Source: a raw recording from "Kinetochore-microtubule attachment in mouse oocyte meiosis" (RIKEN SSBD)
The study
The authors ask how the stability of kinetochore-microtubule attachments is regulated in space and time during meiosis I in mouse oocytes, including the roles of chromosome (bivalent) stretching, Aurora B/C kinases and kinetochore phosphorylation.

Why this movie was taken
It is one of several recordings of oocytes expressing an outer and an inner kinetochore marker; others cover about 5-6 h into meiosis I, or are filed as meiosis II. The folder places this one in the first 5 h of meiosis I, but the stage at the first frame is not recorded. No drug or other treatment is stated; "Nuf" in the file name is unexplained. Left: Hec1-mEGFP (green, outer kinetochore) and tdTomato-CENP-C (magenta, inner kinetochore), a confocal maximum projection of 17 planes 1.5 µm apart, so depth is lost and objects at different heights may overlap. Right: transmitted light, middle plane only. Field 27 µm, 0.060 µm per pixel. 15 frames about 19.5 min apart, 0 to 272.6 min; 3 are missing and black. Fast events fall between frames. Whole-field jumps are probably microscope re-centring. Contrast is fixed per channel for this movie, the image is smoothed, and bleaching is uncorrected; a weak channel may show mostly background. The record does not identify signal away from kinetochores.

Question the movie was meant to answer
How are the inner and outer kinetochore markers distributed, and do their positions relative to each other and the arrangement of the chromosomes change over this period? (Inferred from the markers and folder name; the record does not state the purpose of this file.)

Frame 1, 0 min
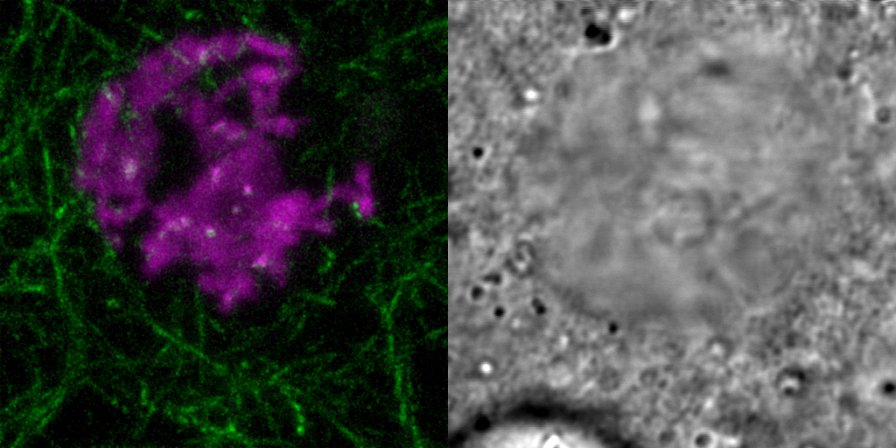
This mouse oocyte is probably at or just after nuclear envelope breakdown, with condensing chromosomes and no spindle yet. In meiosis I, each bivalent joins two homologous chromosomes. Its kinetochores are built on CENP-C at the centromere, with Hec1, part of the Ndc80 complex, as the outer layer that grips microtubules. Mouse oocytes lack centrioles, so many microtubule-organizing centres assemble the spindle over hours. In other work, Aurora B/C phosphorylation of Hec1 weakens early attachments, and stable ones form later as bivalents stretch. The recording can test whether the two kinetochore layers shift relative to each other as the chromosomes become arranged.

Here the chromatin is an irregular, lobed mass about 17 µm across, with no plate. It lies within a smooth, organelle-poor area in transmitted light that has no crisp envelope or obvious nucleolus, so the nuclear territory persists but its barrier may be gone. CENP-C coats the chromatin broadly. Surplus protein may explain this only in part: in sister oocytes whose nucleus is still intact, the same marker shows bare puncta in a faint nuclear haze, so the coat probably arises on entry into M phase. Small Hec1 foci already dot it, including a pair on an outlying lobe, so some outer kinetochores have probably begun loading Hec1. Hec1 also decorates long cytoplasmic filaments, perhaps microtubules bound by surplus Hec1 or assemblies of Hec1 itself. Sister oocytes have them around an intact nucleus, so they precede spindle assembly. They surround the chromatin without forming a bipolar array.

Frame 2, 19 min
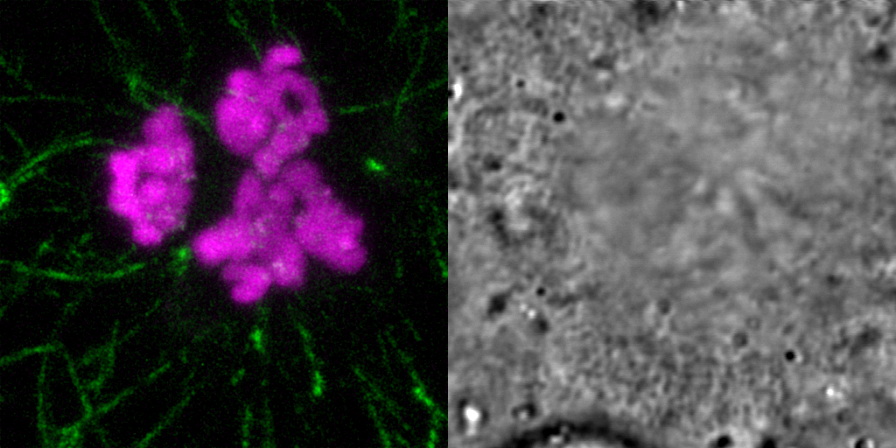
The chromosomes have condensed sharply: the diffuse lobes have resolved into compact, smooth-edged bodies, probably bivalents, packed in three groups. One appears to form a closed loop, as expected of a bivalent held by two crossovers, although overlap in depth could mimic this. The whole set has drawn in only slightly, from about 17 to 15.5 µm, so compaction within each chromosome, more than gathering of the set, explains the change in shape. The CENP-C coat has about doubled in brightness while the chromatin's projected area fell by only a fifth, so more protein has probably bound to the chromosomes as well as being packed more densely.

The Hec1-decorated filaments have thinned from a tangled mesh into sparser fibres, many pointing roughly toward the chromatin, with bright patches close by that could be microtubule-organizing centres or bundles. Cytoplasmic granularity now blurs the edge of the clear nuclear area, strengthening the case for envelope breakdown. No bipolar spindle is visible.

Hec1 foci on the chromosomes are faint against the CENP-C coat, so the spacing between the two kinetochore layers cannot yet be read.

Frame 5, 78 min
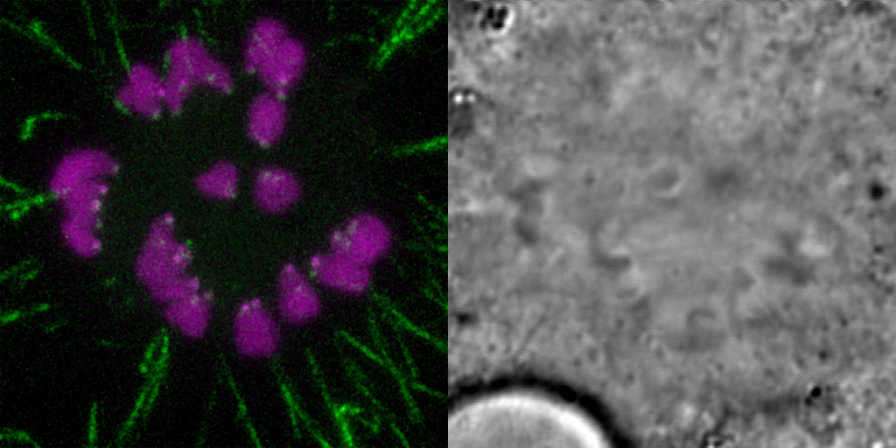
The bivalents have spread from three packed groups into an open ring about 20 µm across, with their kinetochores turned inward. Hec1 foci dot the inner edge of most clusters, while chromosome bulk faces outward. In other studies of mouse oocytes, microtubules first form a ball; sorting of its microtubules lets chromosomes travel along the surface to the rim of the future spindle equator, making a prometaphase belt [PMC12457643]. That is probably happening here, with the belt seen face-on, so any spindle axis would point roughly along the line of sight and its poles would not stand out. The ring's interior has a faint Hec1 haze but no resolved fibres. CENP-C is also slightly raised there, so the haze need not be Hec1 bound to microtubules. The two bodies inside the ring may lie above or below it. The skipped frames hide how the ring formed.

Hec1-decorated filaments remain outside the ring. If a microtubule ball does fill the ring, its lack of clear decoration weakens the earlier identification of these filaments as microtubules.

The CENP-C coat is about half as bright, from bleaching, protein loss or spreading of overlapping chromosomes. CENP-C puncta now stand out at some inner tips, and Hec1 lies on or just beside several, beginning to reveal the layers without giving a reliable spacing.

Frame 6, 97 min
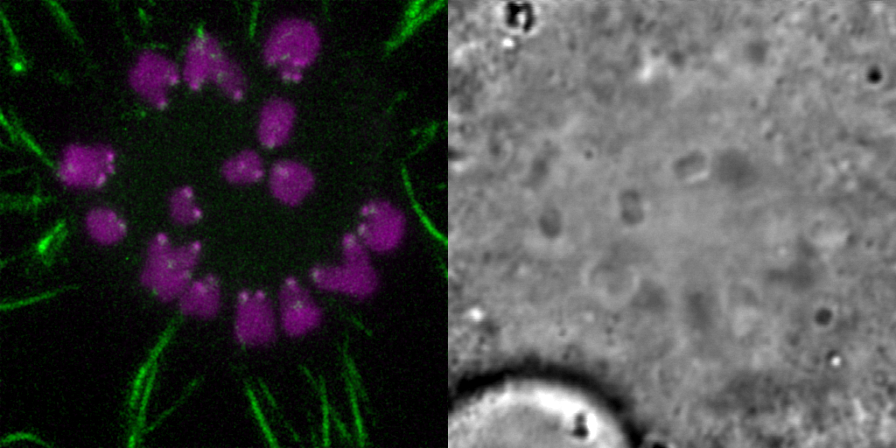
The bivalents are coming apart into individual bodies while keeping the prometaphase belt arrangement. The ring is still about 20 µm across, but the cluster on one flank has split in two, and a small body has separated inward from its neighbours. Sliding along a microtubule surface would probably allow this, though overlap in depth still hides some of the expected 20 bivalents.

Kinetochores still face inward, now often as paired Hec1 and CENP-C puncta on short projections from one bivalent. These are probably the kinetochores of the two homologues, held on the spindle side of the chromosome. Seen face-on, a belt would hide any separation of the pair toward opposite poles, because that would lie in depth. The layers largely overlap, so no change in spacing is measurable.

In transmitted light, one body inside the ring is as sharp as some belt chromosomes, so contrary to my earlier suggestion it may lie near the belt's level; its neighbour is blurrier, probably at another height.

Hec1 filaments still stay outside, with no visible bipolar spindle.

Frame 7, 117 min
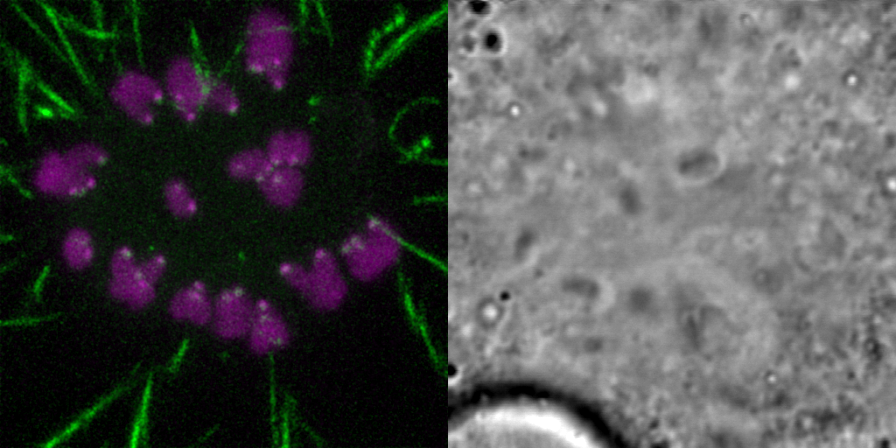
The belt persists while individual bivalents shift within it, as expected while kinetochores are still finding lasting attachments in prometaphase. It still spans about 21 µm, but three bivalents on the lower arc have drawn together, opening a gap beside their neighbour. The small body that had moved inward now lies farther from the belt. The three bodies inside the ring have gathered, with several Hec1 foci where they meet. Their kinetochores may share microtubules there, but bodies at different heights could appear to converge in projection.

Most belt kinetochores still face inward, often as side-by-side pairs. Homologues are not visibly stretched across the plane of view, and Hec1 and CENP-C puncta still largely overlap.

Some Hec1 filaments now cross the belt chromosomes, one reaching a kinetochore cluster, so they are no longer strictly outside. That could mean contact or overlap in depth. The interior shows only a faint haze, so a microtubule ball remains an inference. No bipolar axis shows in the plane of view; one pointing along the line of sight would be missed.

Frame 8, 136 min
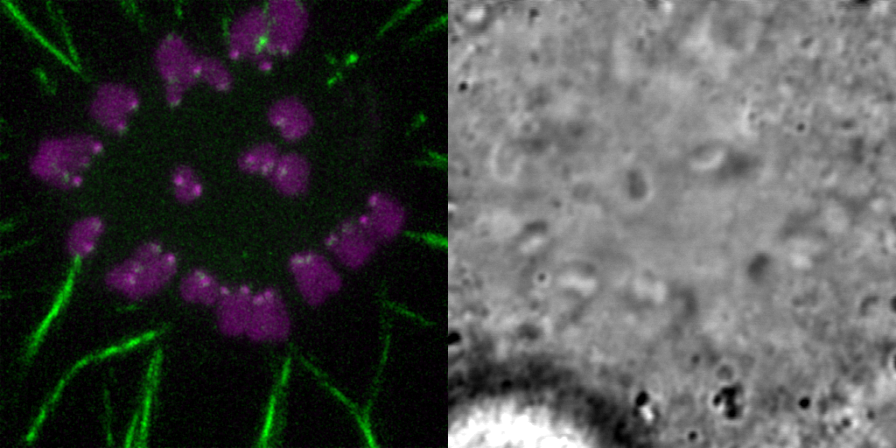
The bivalents are still spreading along the prometaphase belt and have not yet filled the space inside it. The belt remains about 22 µm across, and on one flank a compact cluster has drawn out along the arc into at least two bodies, their kinetochores lined up along the inner edge. Neighbours on the lower arc have closed up, with a similar row of Hec1 and CENP-C puncta. This fits kinetochores sliding along a shared inner surface, though no microtubules are resolved there.

Of the three interior bodies, one has moved about 2–3 µm from the other two, so their earlier convergence was brief or an effect of projection and is weak evidence for shared microtubules.

The filament that seemed to reach a kinetochore cluster no longer does so; most Hec1 filaments stop at or short of the chromosomes' outer faces, although bright Hec1 signal now overlies the top cluster. Stable kinetochore attachment by these filaments therefore looks unlikely. Inner and outer markers still largely overlap, with no clear bivalent stretching or bipolar axis in the plane of view.

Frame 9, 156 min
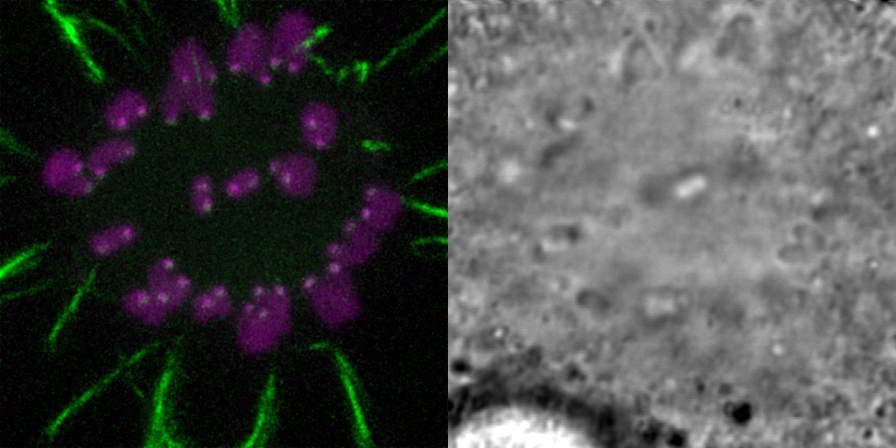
The bivalents are separating into individual bodies while keeping the prometaphase belt, still about 21 µm across, and a few now lie with a kinetochore near each end. On one flank, a rounded bivalent with two inward-side kinetochores has become a short rod with Hec1 and CENP-C puncta at opposite ends, their projected separation rising from roughly 1.5 to 2.0 µm. That could be an early pull on the two homologues, but rotation into view would look the same. The small interior bodies also carry end-placed puncta without clear lengthening, and the pairs across the set point in different directions, so no axis is shared in the plane of view; one along the line of sight would not show. Most other belt kinetochores remain on inner tips, including two on a splayed upper body.

The Hec1 filament whose tip touched the flank bivalent is now separated from it by a gap, further evidence against stable attachment. Fine Hec1 streaks overlie the splayed body, perhaps only in projection. The kinetochore layers still mostly overlap.

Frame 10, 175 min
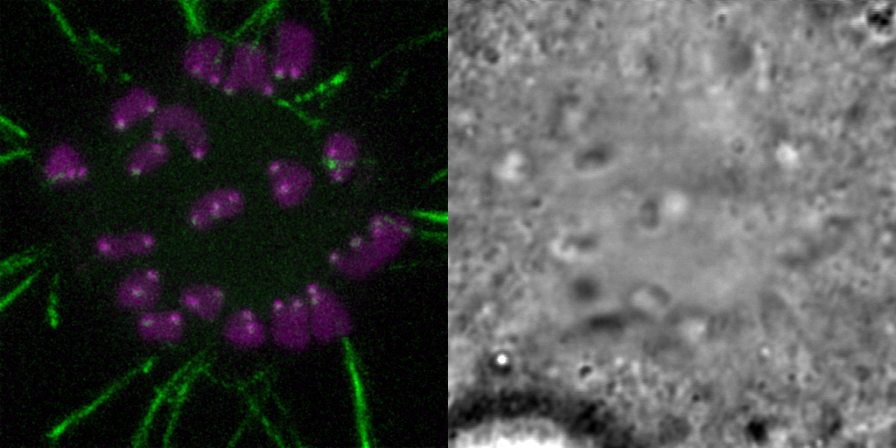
Some bivalents are probably starting to come under opposing pull, although the prometaphase belt persists at about 22 µm across. In the flank rod, the Hec1/CENP-C puncta at its two ends have moved from roughly 2.0 to 2.7 µm apart. The body has lengthened and narrowed with them, which fits stretching of the homologues, though tilting into the plane of view could add to it. Near the upper flank, a bowed bivalent now has a kinetochore at each end, also about 2.7 µm apart. It probably emerged from the splayed body, which has come apart. Both ends bend toward the ring's interior, so a shared inward pull would also explain its shape.

Most neighbours still have paired kinetochores on their inner side, and the elongated axes differ, so no common axis shows in the plane of view. Two interior bodies have met or now overlap in depth.

A bright Hec1 patch lies between the two kinetochores of one belt bivalent. It is probably filament material touching or overlying the chromosome rather than kinetochore loading. Inner and outer markers still largely overlap.

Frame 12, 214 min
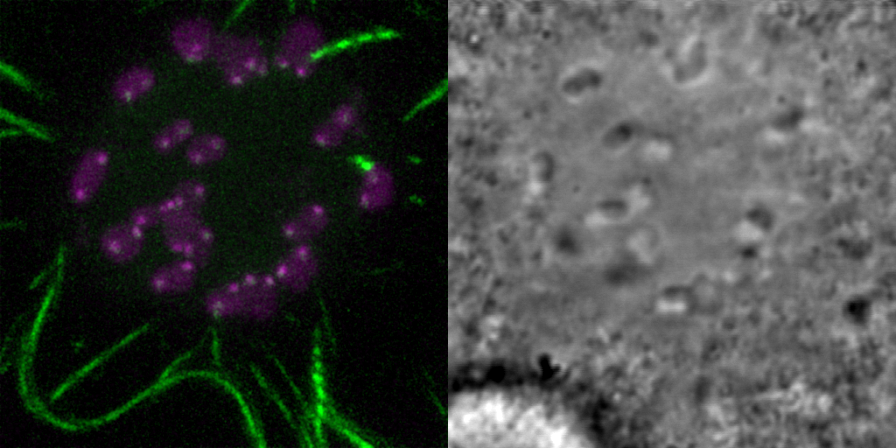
Bivalents are orienting along a shared axis as the prometaphase belt contracts and fills in, an early sign that the microtubule array is bipolar. The set has shrunk from about 22 to 19 µm across, and bivalents now occupy the former hollow. Of 15 bivalents with readable Hec1/CENP-C pairs, 13 point within about 30° of one direction, whereas the pairs at 175 min shared none. Their kinetochores are about 1.2–2.5 µm apart, no farther than the longest pairs at 175 min, so the visible change is in orientation; stretch in depth cannot be read. Two pairs, in the top and bottom groups, still lie across this direction with both kinetochores inward, so orientation is incomplete. The belt is probably turning into a plate, tilted toward the viewer so that it looks like a disc.

Several interior bodies are also distinct in the middle transmitted-light plane, arguing against a purely projected effect. The skipped frame prevents following individual chromosomes inward. In other work, bivalents that move to the inner part of the equator stretch first [PMC12457643].

Hec1 filaments outside now include a long, curved bundle. One ends at a top bivalent, but none link the aligned kinetochores to a pole, so the aligning microtubules remain inferred. Inner and outer markers still largely overlap.

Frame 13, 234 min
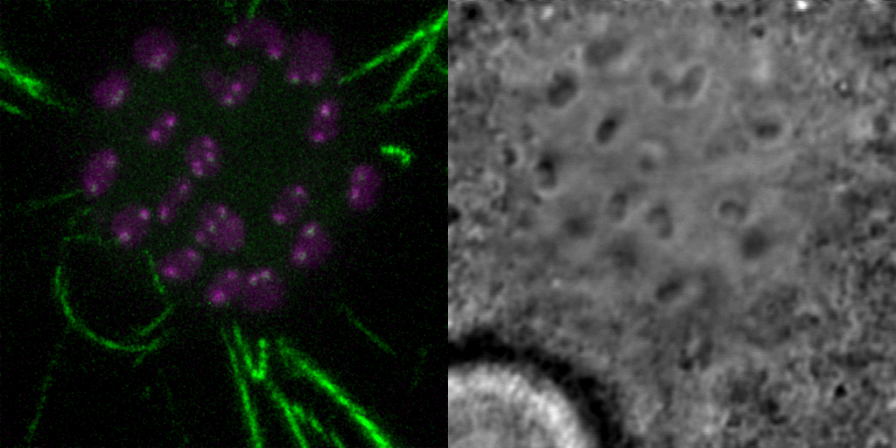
Bivalents keep their shared orientation while the set tightens, which strengthens the case for a bipolar axis. Of 16 readable Hec1/CENP-C pairs, 14 lie within about 30° of one direction, close to that at 214 min, and their typical separation is unchanged at about 1.5 µm. The clearest exceptions are at the top: an arched bivalent has its kinetochores at its two inward ends, about 2.7 µm apart and across the shared axis, and a neighbour also holds both on its inward side.

A V-shaped bivalent nearby, clear in transmitted light too, points its arms outward, with both kinetochores near the inward apex. Those kinetochores are only about 0.9 µm apart but separate along the shared axis, so the V need not mean that the homologues are held toward the same side. It could be an oriented bivalent whose arms are pushed out of the spindle; sister oocytes seen from the side carry such bivalents at the spindle's edge.

The chromosome set has narrowed from about 19 to 18 µm, the crowded lower row has resolved into separate bodies, and about 18 are now distinguishable.

The Hec1 patch beside one flank bivalent has moved clear of it, supporting filament material rather than kinetochore loading. Outside, filaments have rearranged, one into a loop, without linking kinetochores to poles. Inner and outer markers still largely overlap.

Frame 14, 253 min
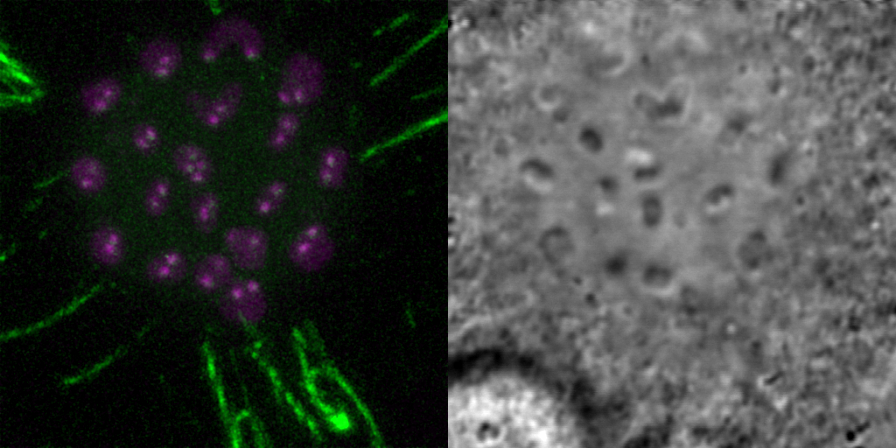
The bivalents are tilting together toward the line of sight while holding a common orientation. Fifteen of 19 readable Hec1/CENP-C pairs still point within about 30° of the direction seen at 234 min, yet their typical projected separation has dropped from about 1.5 to 0.9 µm; one upper inner pair went from roughly 1.2 to 0.8 µm. A change shared by nearly every bivalent, with direction kept, is more simply a swing of the whole array than a release of tension in each one. The disc is therefore probably a plate seen nearly down its spindle axis, which hides how far the homologues are stretched.

One crowded group below the centre has resolved into separate bodies, bringing the count to about 19, close to the expected 20. The set has narrowed from about 18 to 17 µm but is no shorter.

The top bivalent keeps its arch, with kinetochores at its inward ends about 2.5 µm apart and across the shared direction, so it has probably not joined the others. Its V-shaped neighbour keeps both kinetochores near its inward apex, separated along the shared direction like the rest.

The outer Hec1 loop has disappeared, while other bundles have rearranged. The layers still largely overlap.

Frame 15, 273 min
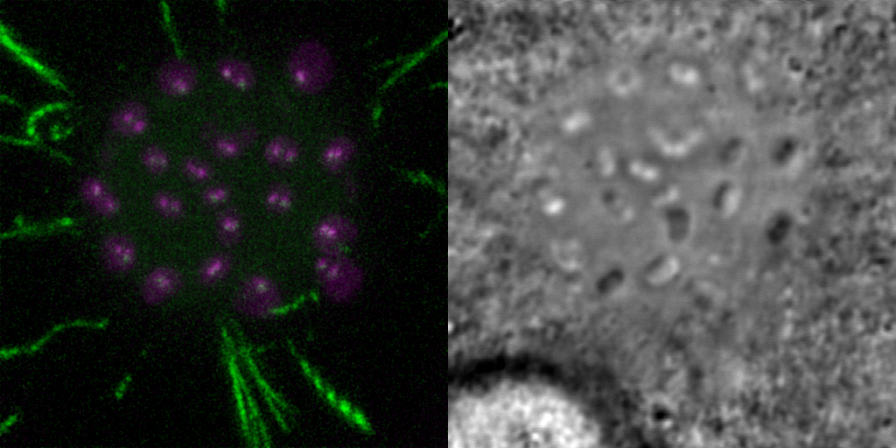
All 20 expected bivalents are now distinguishable, spread as separate bodies over a nearly round disc that is probably a metaphase-like plate seen almost end-on. The set has shortened from about 18 to 16.5 µm while its width barely changed. In 12 bivalents both kinetochores can be read, and all 12 Hec1/CENP-C pairs point within about 30° of one direction. They are only about 0.4–1.3 µm apart, and in most of the others the two kinetochores nearly coincide. The shared direction has turned by roughly 80–100° since 253 min, as expected if a common axis close to the line of sight rocked slightly. Short pairs therefore say little about stretch: in a sister oocyte whose spindle lies side-on, homologous kinetochores are about 3–4 µm apart.

The top arch has apparently become a compact rod, its kinetochores closing from roughly 2.5 to 1 µm and turning into the shared direction, so this late bivalent has probably oriented with the rest. Its inner neighbour stays V-shaped, with its kinetochores at the inward apex.

In transmitted light, nearly all the bivalents are visible in the one middle plane, which favours a flat set over a ball this wide. Upper-left bivalents appear mostly bright and right-hand ones mostly dark, which fits a slight tilt of that plate. Biorientation is likely but not shown, since no fibres to the poles are resolved.

Outside, Hec1 filaments have regrouped into a fan below the set, and one strand touches or overlies the lower edge. None visibly links kinetochores to a pole. The layers still largely overlap.

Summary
In meiosis I, each bivalent must connect its two homologues' kinetochores to opposite spindle poles, and mouse oocytes build that spindle without centrioles. At 0 min the chromatin was a lobed mass with small Hec1 foci, probably near envelope breakdown. By 19 min it had condensed into compact bodies. By 78 min these formed an open ring 20 µm across, kinetochores inward, like the prometaphase belt that other work places at the rim of the future spindle equator [PMC12457643]. It persisted through 175 min, probably seen face-on, with kinetochores engaging an unresolved inner microtubule mass.

From 156 min some bivalents carried kinetochores at opposite ends, up to about 2.7 µm apart at 175 min, but their directions were not shared. By 214 min the belt had contracted, bivalents occupied the former hollow, and 13 of 15 readable kinetochore pairs pointed the same way. This common orientation lasted to the end. From 234 to 273 min the pairs shortened together in projection, from about 1.5 to 0.8 µm, and their shared direction swung round. At 273 min all 20 bivalents lay in a disc about 17 µm across. That is best explained by a plate whose axis tilted nearly into the line of sight, not by loss of tension. Biorientation is likely but was not shown directly, and anaphase was not seen.

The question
Partly. Chromosome arrangement clearly changed: a mass (0 min), an inward-facing belt (78 min), end-placed kinetochores on some bivalents (156 min), a filled interior with a shared kinetochore axis (214 min) and a disc of separate bivalents (273 min). CENP-C marked both chromosome bodies and kinetochore puncta, which became easier to distinguish as the coat dimmed. Hec1 marked kinetochores, cytoplasmic filaments and, faintly, the chromosome-bearing area, where CENP-C was also slightly raised. From 78 min, wherever puncta were clear, the two markers largely overlapped, and pair spacing measured with either marker gave no consistent difference. Small shifts are not excluded: smoothing blurs the layers, and a poleward shift would lie in depth here. Homologue stretch is likewise hidden by tilt.

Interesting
1. Hec1 filaments changed from a mesh (0 min) to thick bundles that mostly stopped short of the chromosomes. Sister oocytes have them around an intact nucleus, and a formed spindle in a 5 h sister contains a smooth Hec1 haze but not these filaments, so they are not spindle fibres. They could be cytoplasmic microtubules bundled by surplus Hec1, or Hec1 assemblies; I am unsure which. Tubulin co-imaging, nocodazole and a microtubule-binding-deficient Hec1 would distinguish these.

2. The CENP-C coat on chromosome bodies dimmed to about a third between 78 and 273 min while the puncta kept their height above it. Bleaching alone should dim both, so arm-bound protein is probably lost, or centromeric protein is replenished; confidence is moderate. Sister oocytes lack the coat before envelope breakdown, so it may be specific to early M phase. Lower expression, photobleaching recovery and a histone reference would test it.

3. Bivalents probably orient at different times. Most shared an axis by 214 min, but a bent bivalent at the top held its kinetochores 2.5–2.7 µm apart across that axis until 253 min and apparently joined it by 273 min. A V-shaped neighbour, with outward arms and kinetochores near the apex, was aligned with the rest at 234 and 253 min, so bent shape alone does not show attachment toward the same side. The directions are fairly secure; the attachment state is a guess. Faster three-dimensional tracking with cold-stable microtubule staining, and altered Aurora B/C activity, could test it.

